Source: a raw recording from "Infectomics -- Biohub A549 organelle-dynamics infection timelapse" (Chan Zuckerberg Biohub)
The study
Live A549 human lung adenocarcinoma cells carrying fluorescent organelle reporters are filmed in 3D on Mantis, a label-free and light-sheet microscope, uninfected or infected with Zika or dengue virus (MOI 5 in this experiment).

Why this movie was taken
It is one of 12 uninfected control fields (wells B1, B4) for comparison with infected wells; no virus or vehicle was added. It was not chosen for what it shows and may be uneventful. Top: light-sheet fluorescence, green = G3BP1, a cytosolic protein that gathers in stress granules. Magenta is the viral-sensor channel, but this well shows only background there, so its cells appear to lack the sensor. Bottom: label-free phase of the same field, one plane. 0.190 µm per pixel; 22 frames, 27.8 min apart, from 5 h to 14.73 h after the other wells were infected (taking the archive's time as the first frame). The record lists 'Frames empty in the archive, shown black: 2'; whether this is frame number 2 or a count is unclear. Fluorescence is a projection that may not span the cells' whole depth, at gamma 0.7 and fixed contrast; the brightest parts can saturate. Bleaching, drift and focus are uncorrected. Fields of one well may overlap.

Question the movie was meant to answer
How are G3BP1 and the cells' shape and behaviour over about 10 h without virus, and does either change?

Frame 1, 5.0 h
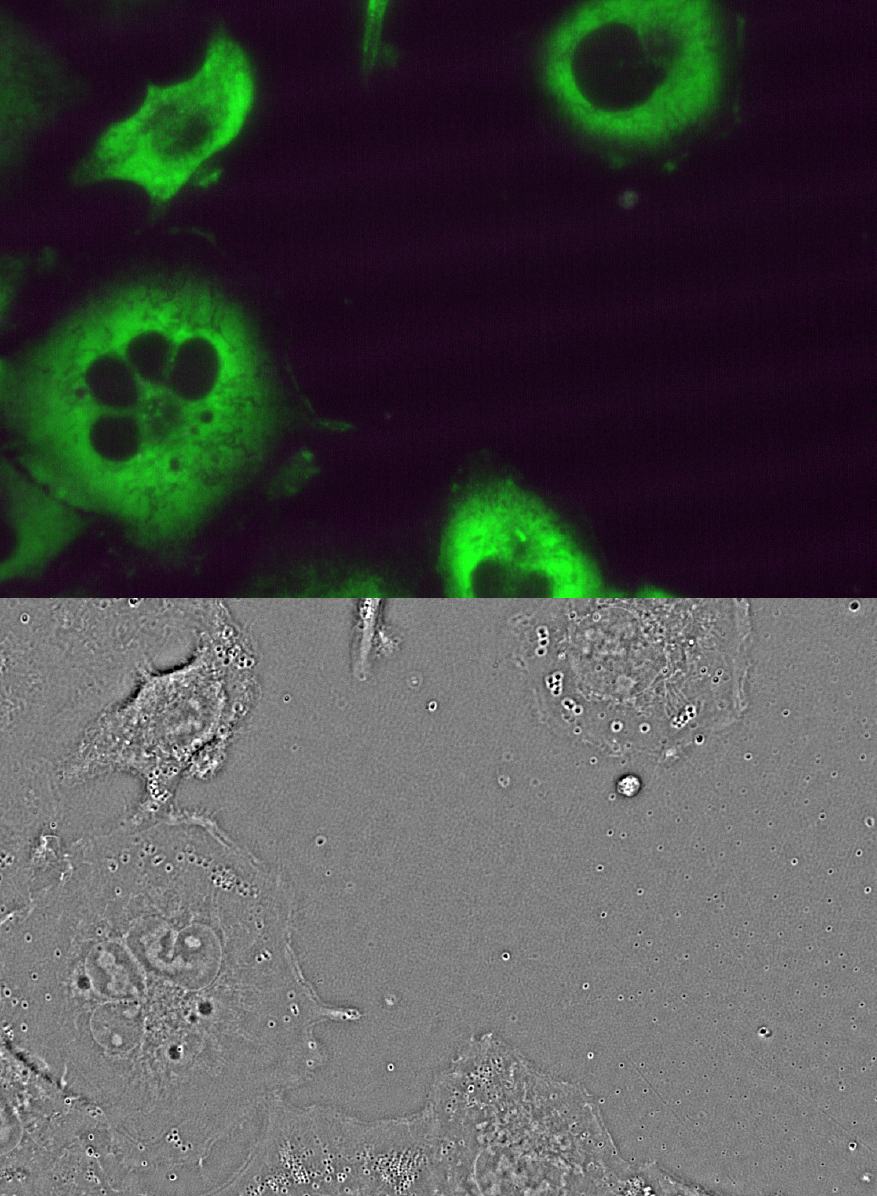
These A549 lung carcinoma cells carry G3BP1, an RNA-binding protein that normally stays dispersed in the cytosol. In other work, when stress stalls translation and releases mRNA from ribosomes, G3BP1 binds that RNA and condenses with it into stress granules. Flaviviruses such as Zika and dengue can interfere with this response (PMC6613768), so these uninfected cells test how G3BP1 and cell shape behave when left alone.

The cells are now in a largely unstressed state: G3BP1 fills the cytoplasm and is kept out of the nuclei, with no field of bright granules. A few small specks between the nuclei of the large cell and a short bright rod in the lower cell are the exceptions, too few and ill-defined to call stress granules. Fine dark threads in the large cell are probably mitochondria or other organelles displacing cytosol, and the small round voids beside its nuclei match dense bodies in phase, perhaps vacuoles or lipid droplets.

That cell shows four rounded nuclear profiles, hence 'the four-nucleus cell', though the count is uncertain: the two nearest the open substrate seem to share an outline and a looping nucleolus in phase, so they may be lobes of one nucleus. Failed cytokinesis or fusion, with lobing, would be plausible in a cancer line. The cell is spread flat, its lamella so thin that G3BP1 signal fades before the phase edge. Its smaller neighbour is compact and angular, with brighter signal that may partly reflect thickness. Open substrate leaves room to migrate.

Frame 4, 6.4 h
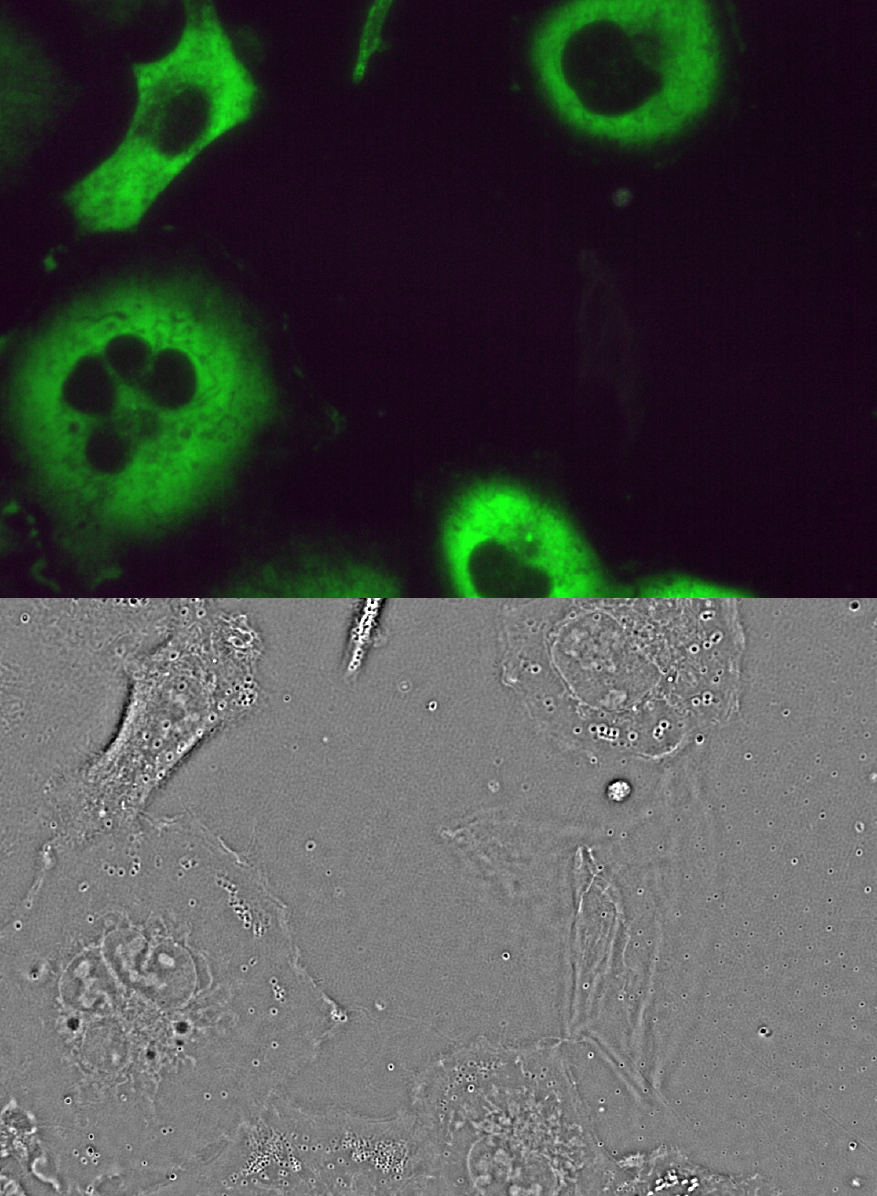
G3BP1 stays dispersed while the cells keep crawling, so vigorous shape change is not triggering stress granules here. The few specks in the lower cell persist without multiplying, and those between the large cell's nuclei are dimmer but still present, in a small G3BP1-poor pocket.

The compact, angular cell has polarised: it first pushed a broad process toward the four-nucleus cell, then lengthened along that cell's edge, its sides drawn straight or concave. From 5.9 h it also carries a ruffling lamella, almost free of G3BP1, on the opposite flank facing open substrate, so it protrudes at two ends. Actin-driven protrusion with actomyosin tension along the sides would produce this over an hour or so. The four-nucleus cell remains well spread, its side projection shortened to a small tip. The neighbour at its lower-left border has largely withdrawn from the field, leaving G3BP1-containing bits, probably retraction remnants or ruffles of the withdrawn edge.

A folded, very thin sheet has appeared on the open substrate within one interval, almost without G3BP1 signal. Its sudden arrival suggests a settled membrane remnant, though a thin lamella of a cell with little reporter is possible; adhesion and active edges later would favour the latter.

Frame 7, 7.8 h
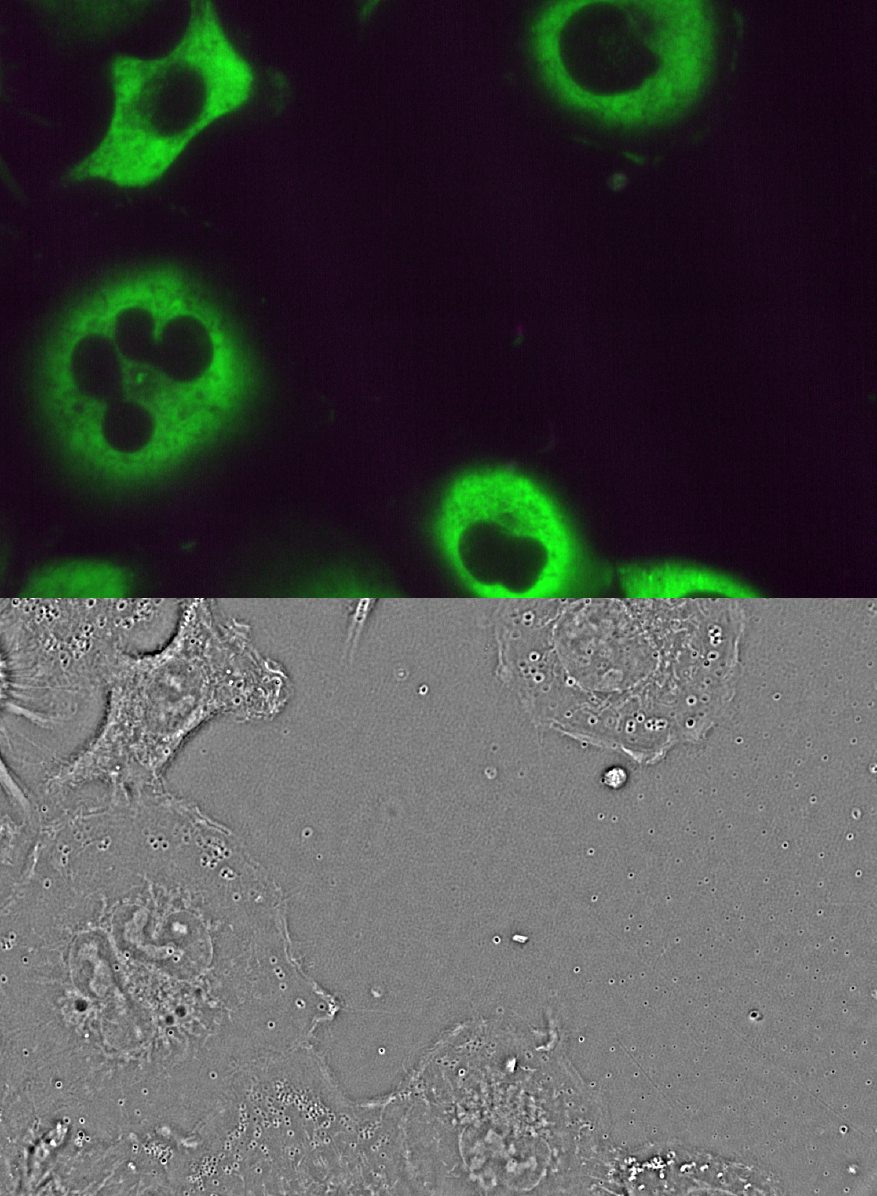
The cells keep remodelling their edges while G3BP1 stays dispersed, so nothing yet indicates a stress-granule response. The compact cell draws back the G3BP1-filled end of its process by several micrometres, leaving a tapered tail and fine strands against the four-nucleus cell. On its opposite flank the ruffling lamella, almost free of G3BP1, stays active over open substrate and extends farther. Its nucleus hardly moves, so this is probably actin-driven repolarisation rather than translocation.

The four-nucleus cell keeps its broad phase outline; its G3BP1 area shrinks, recovers and shrinks again while its nuclei look sharper, so a shift in imaging depth is likelier than a change in the cell. The specks between its nuclei now form a small, more distinct cluster, perhaps within a crowded Golgi–centrosome region.

The lower cell ruffles at its upper margin. Its nucleus comes into fuller view, partly because the field shifts by about 4 µm after 6.9 h, and is bilobed; phase shows no boundary between the lobes, so it is probably one indented nucleus. The thin sheet vanished within one interval, favouring a loose remnant over an adherent lamella.

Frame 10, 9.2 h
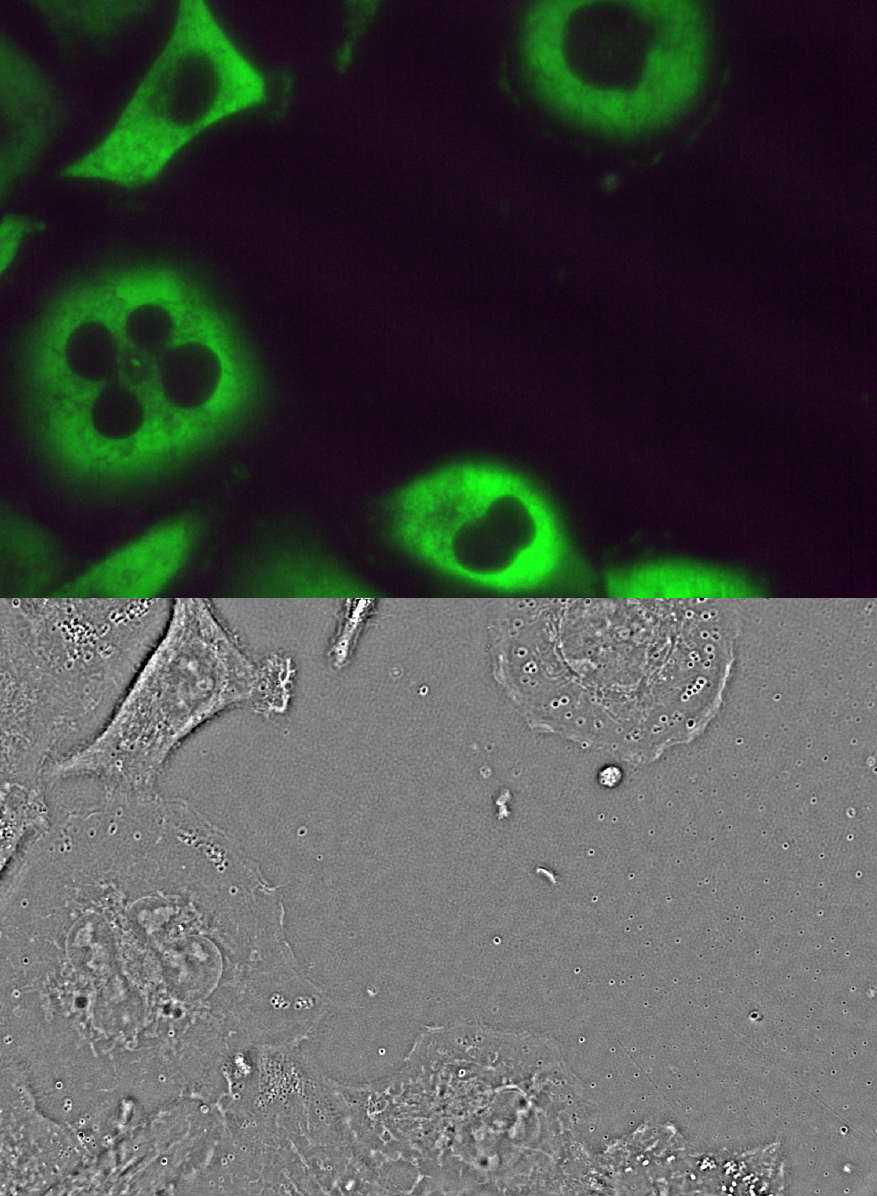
The cells stay motile and G3BP1 stays diffuse, so crowding and reshaping still bring no visible stress-granule response. The compact cell becomes spindle-shaped: its tail stretches out at 8.2 h, just as the ruffle on its opposite flank collapses. The tail is short again at 8.7 h while the ruffle begins to re-form, and by 9.2 h both ends are extended. Two opposed ends, neither clearly winning, probably explain its small net movement. A dim, flat neighbour spreads into the gap beside it, and a G3BP1-filled process advances under the four-nucleus cell.

The lower cell extends its cytoplasm toward the four-nucleus cell, and its bilobed nucleus tilts and moves inward as one unit. The lobes therefore seem joined or tightly coupled, and are probably turned by microtubule motors or actin flow.

In the four-nucleus cell, the nuclei separate slightly into a ring around a G3BP1-poor centre that still holds the small specks. This fits a shared centrosome–Golgi region, though no marker confirms it. Its G3BP1 area has widened again, so the earlier shrinkage was not lasting.

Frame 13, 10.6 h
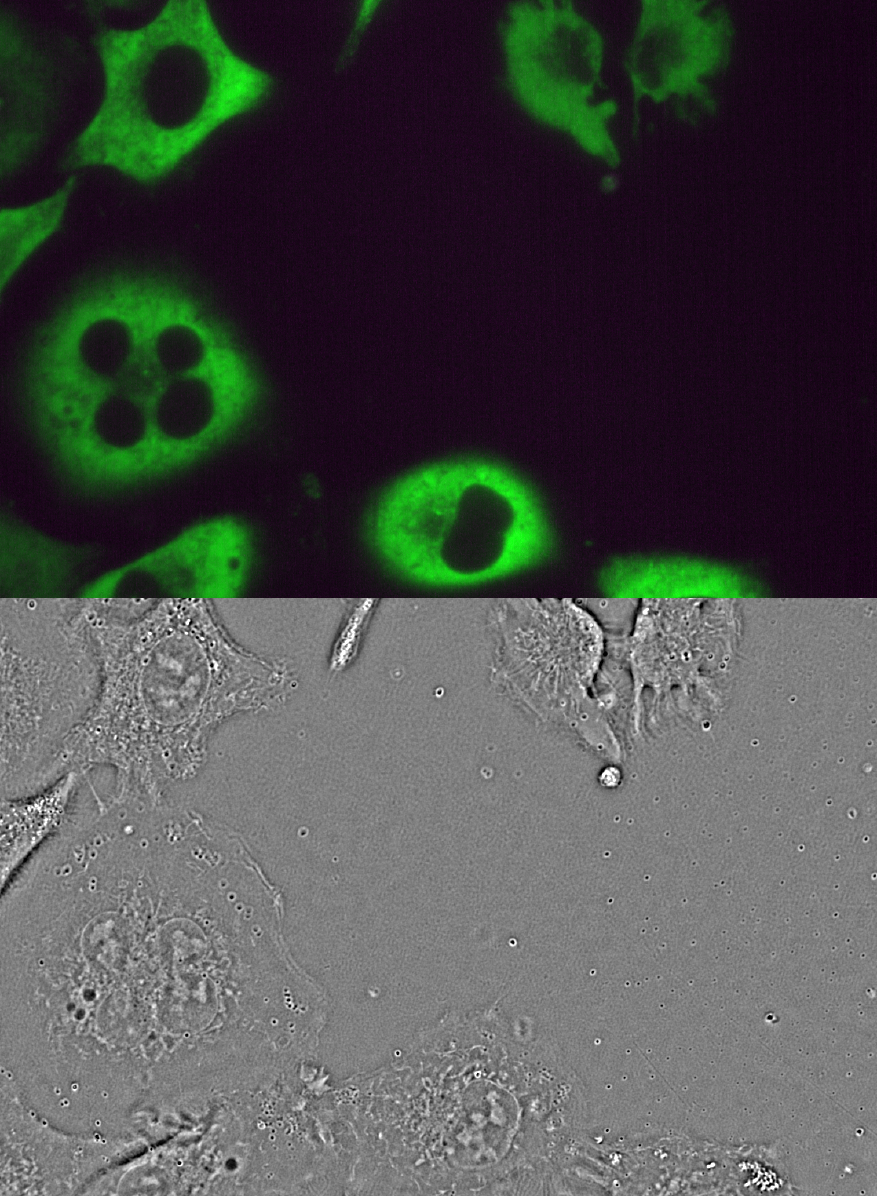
The cell across the open substrate divides, the clearest event so far. At 9.6 h it is still flat and its nucleus still excludes G3BP1, but the nucleoli seen at 9.2 h have given way to granular nuclear texture, so it is probably in prophase. By 10.1 h it has rounded up, tethered by radiating retraction fibres. G3BP1 now spreads almost throughout it, as expected once the nuclear envelope breaks down; the dimmer central band, probably the chromosomes, lies across the axis along which the daughters separate. By 10.6 h two daughters are respreading over the old footprint with irregular, ruffling edges, and dark nuclei are re-forming. Abscission cannot be judged. The cell's summed G3BP1 signal halves at rounding and returns in the respreading daughters; part of the tall rounded cell probably lies outside the sampled depth. Neither rounding nor division brings visible stress granules.

The dim neighbour beside the lower cell withdraws abruptly after 9.6 h, leaving G3BP1-containing fragments that largely clear by 10.6 h; retraction seems likelier than death, though its body is out of view. The adjoining G3BP1-filled cell moves in, bringing its nucleus into the field.

The compact cell shortens and broadens, its nucleus appearing larger, consistent with flattening. The four nuclei tighten into a squarer ring around persistent specks.

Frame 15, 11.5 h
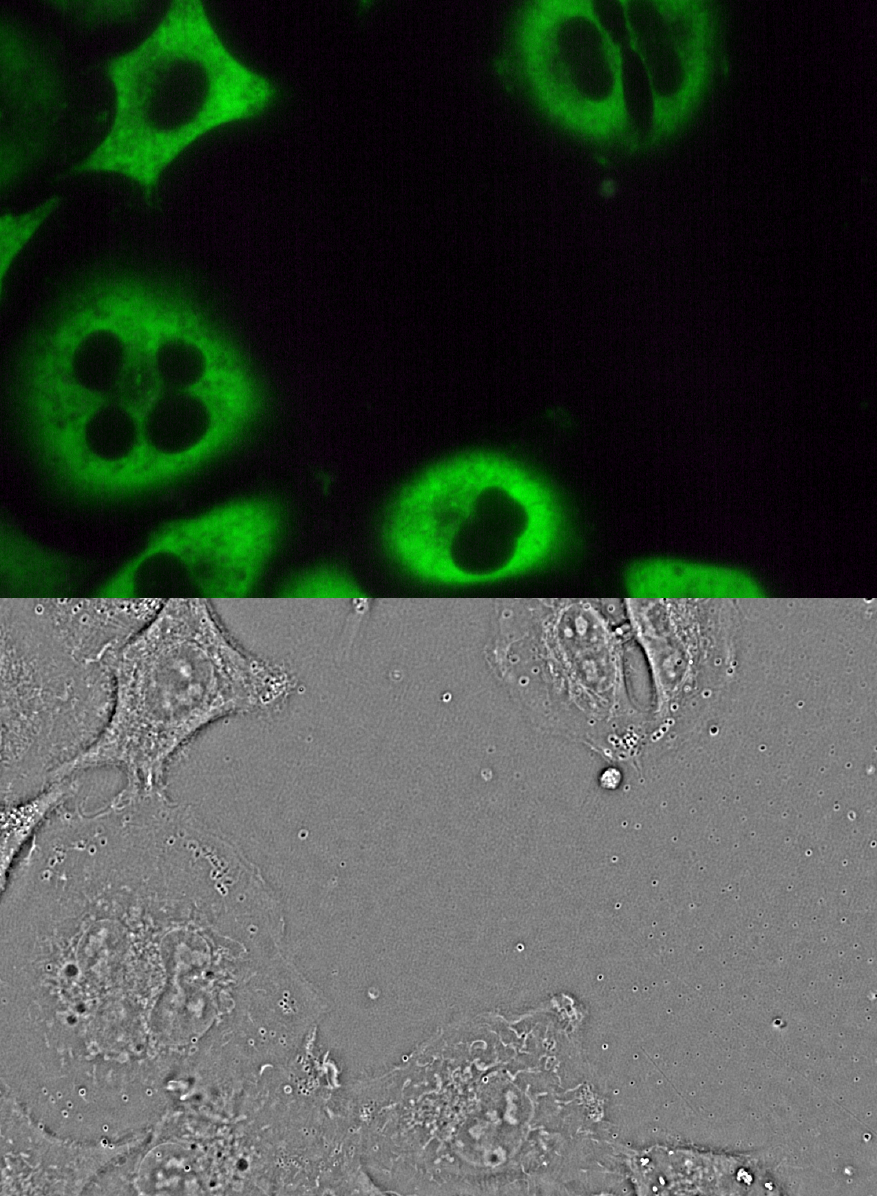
The two daughters complete most of their return to interphase shape. By 11.0 h their nuclei are again clear G3BP1-free ovals and nucleoli already show in phase in at least one, becoming distinct in both by 11.5 h, so nuclear exclusion has been restored and ribosome production is probably restarting. Their ragged edges smooth into thin lamellae, and they lie side by side with the gap narrowed to a slit, touching at points. A small dense body at one contact could be a midbody, but abscission still cannot be judged. Their summed G3BP1 signal stays close to its level at 10.6 h; they look clearer at 11.0 h mainly because the image background drops across the field.

The lower cell pushes a ruffling, nearly G3BP1-free protrusion over open substrate, while its bilobed nucleus shifts little. The compact cell draws its sides concave between anchored corners, as cortical tension would. A G3BP1-filled cell advances between the lower cells, into the space the dim neighbour vacated; it may be that same cell returning, which would fit retraction rather than death. The four-nucleus cell keeps its specks, and no cell gains stress granules.

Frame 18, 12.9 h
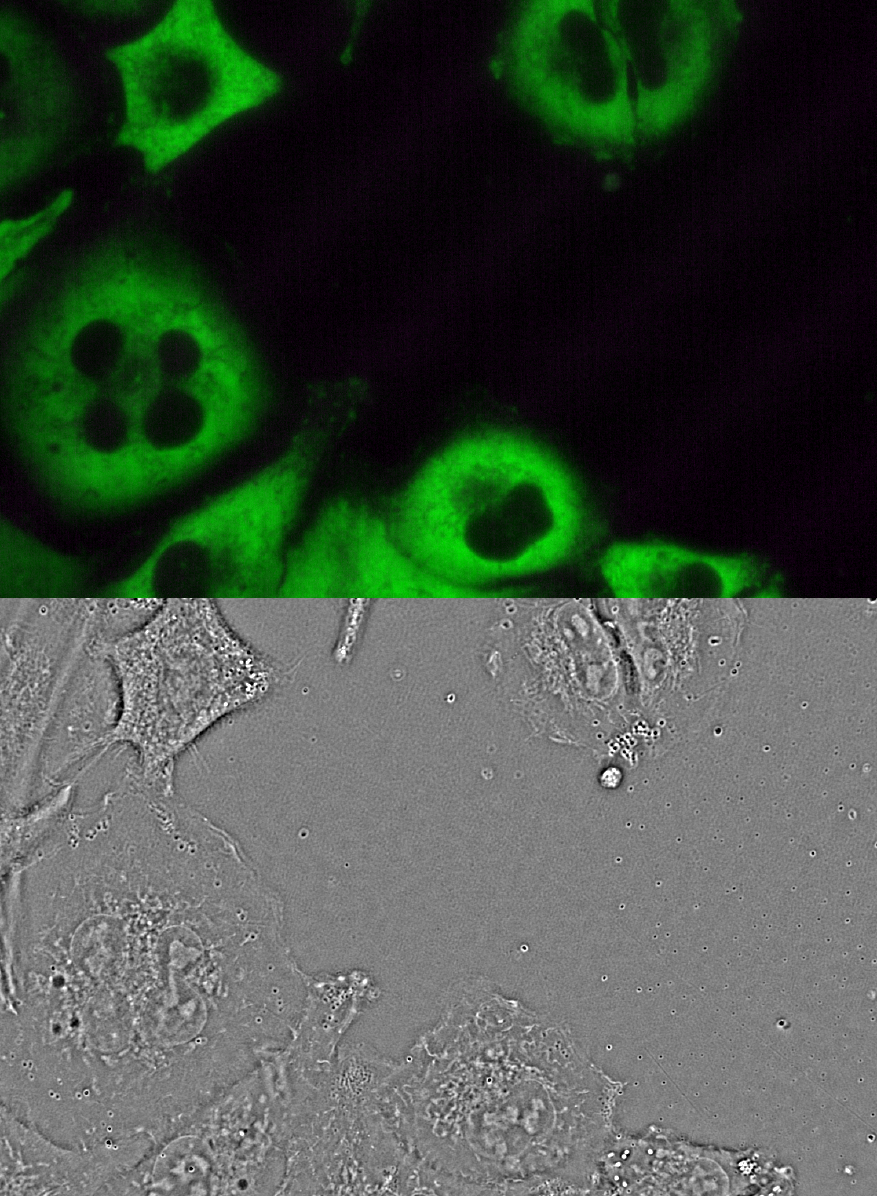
The compact cell is probably entering mitosis. Its nucleoli, clear in phase until 12.4 h, are gone at 12.9 h, its nuclear outline is blurred, and G3BP1 hazes the nuclear border while the cell is still spread: this fits late prophase. Other cells keep sharp nucleoli in the same frame, so focus alone does not explain it. It regrows its tail by 12.4 h and loses it by 12.9 h, leaving fine retraction fibres.

The lower cells close the gap between them by protruding, while G3BP1 stays dispersed in their cell bodies. The cell beneath the four-nucleus cell sends a thin process past that cell's edge, and the G3BP1-filled neighbour wedges in against the bilobed cell. At 12.9 h the process tip carries tiny G3BP1 dots where phase is granular; these are probably local thickenings or vesicle-associated signal in a thin lamella rather than stress granules, since no cell body matches them. The cell to the right ruffles or blebs vigorously at 11.9 h, then flattens and brings its nucleus into view. The daughters press closer along their slit.

The four-nucleus cell's central specks are now barely visible, but nuclei look hazier and thin margins clearer, so sampling nearer the substrate could explain this. Another folded sheet comes and goes beside it, again suggesting loose material.

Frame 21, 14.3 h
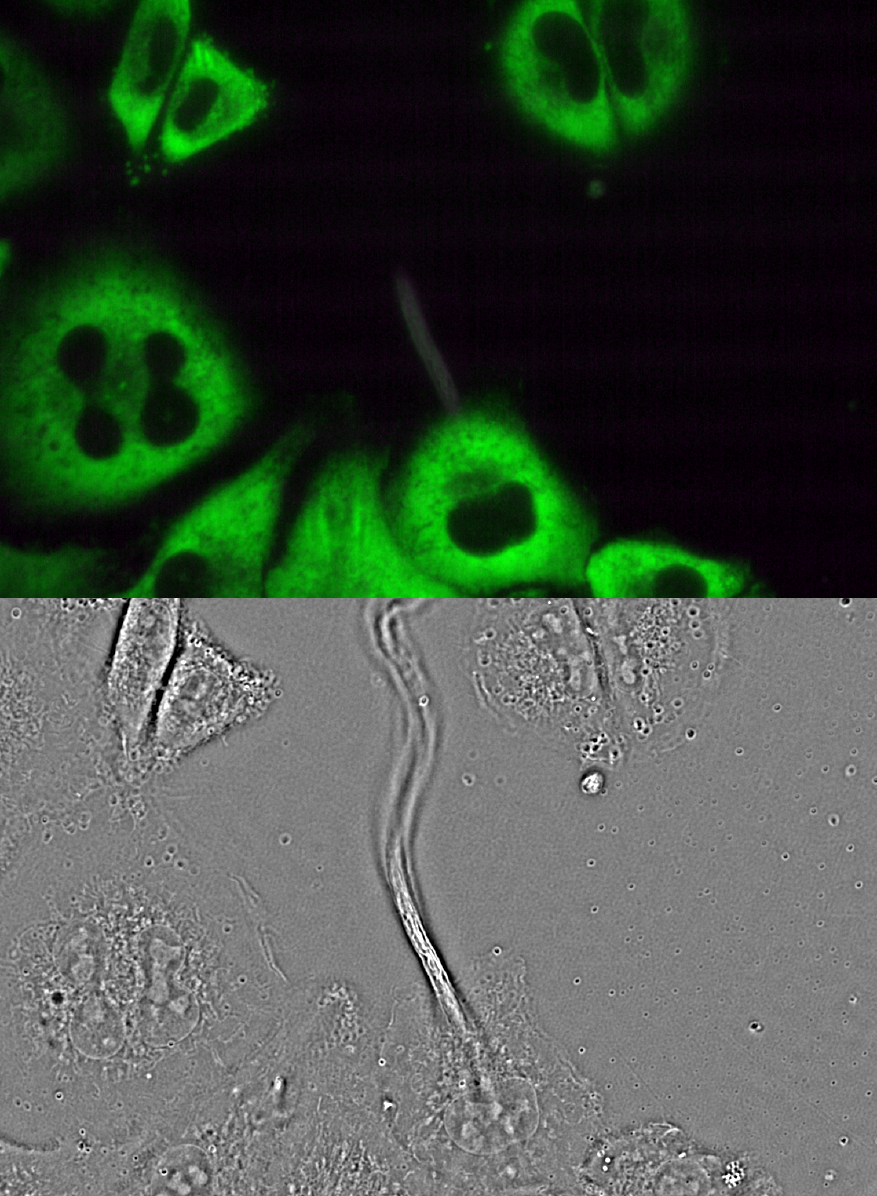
The compact cell divides, the second mitosis in this field, so its earlier shuffling ended in cell division rather than migration. It rounds up by 13.3 h, with G3BP1 spread almost throughout, as expected after nuclear envelope breakdown. Its summed signal drops to about a third and largely returns in the daughters, so part of the tall rounded cell probably escapes sampling. By 13.8 h it is two daughters with dark nuclei, so the exclusion of G3BP1 returned within one interval. By 14.3 h they are angular and respreading side by side; abscission cannot be judged. The G3BP1 dots at their outer edges are probably small blebs or retraction remnants, since their cell bodies lack granules.

The dots in the lower process tip are gone by 13.3 h, which fits transient thickenings better than stress granules. The bilobed cell pushes a pointed lamella over open substrate; one continuous phase outline encloses both lobes of its nucleus, favouring a single indented nucleus. The four-nucleus cell's central speck brightens again, supporting a sampling effect earlier. Its nuclei draw into two dumbbells, and in the one nearer the open substrate nucleolar material runs through the waist, so those two profiles are probably lobes of one nucleus.

A long, ribbon-like fibre shifts position between frames and mostly glows in both channels. It is probably autofluorescent loose material, not G3BP1 or viral-sensor signal.

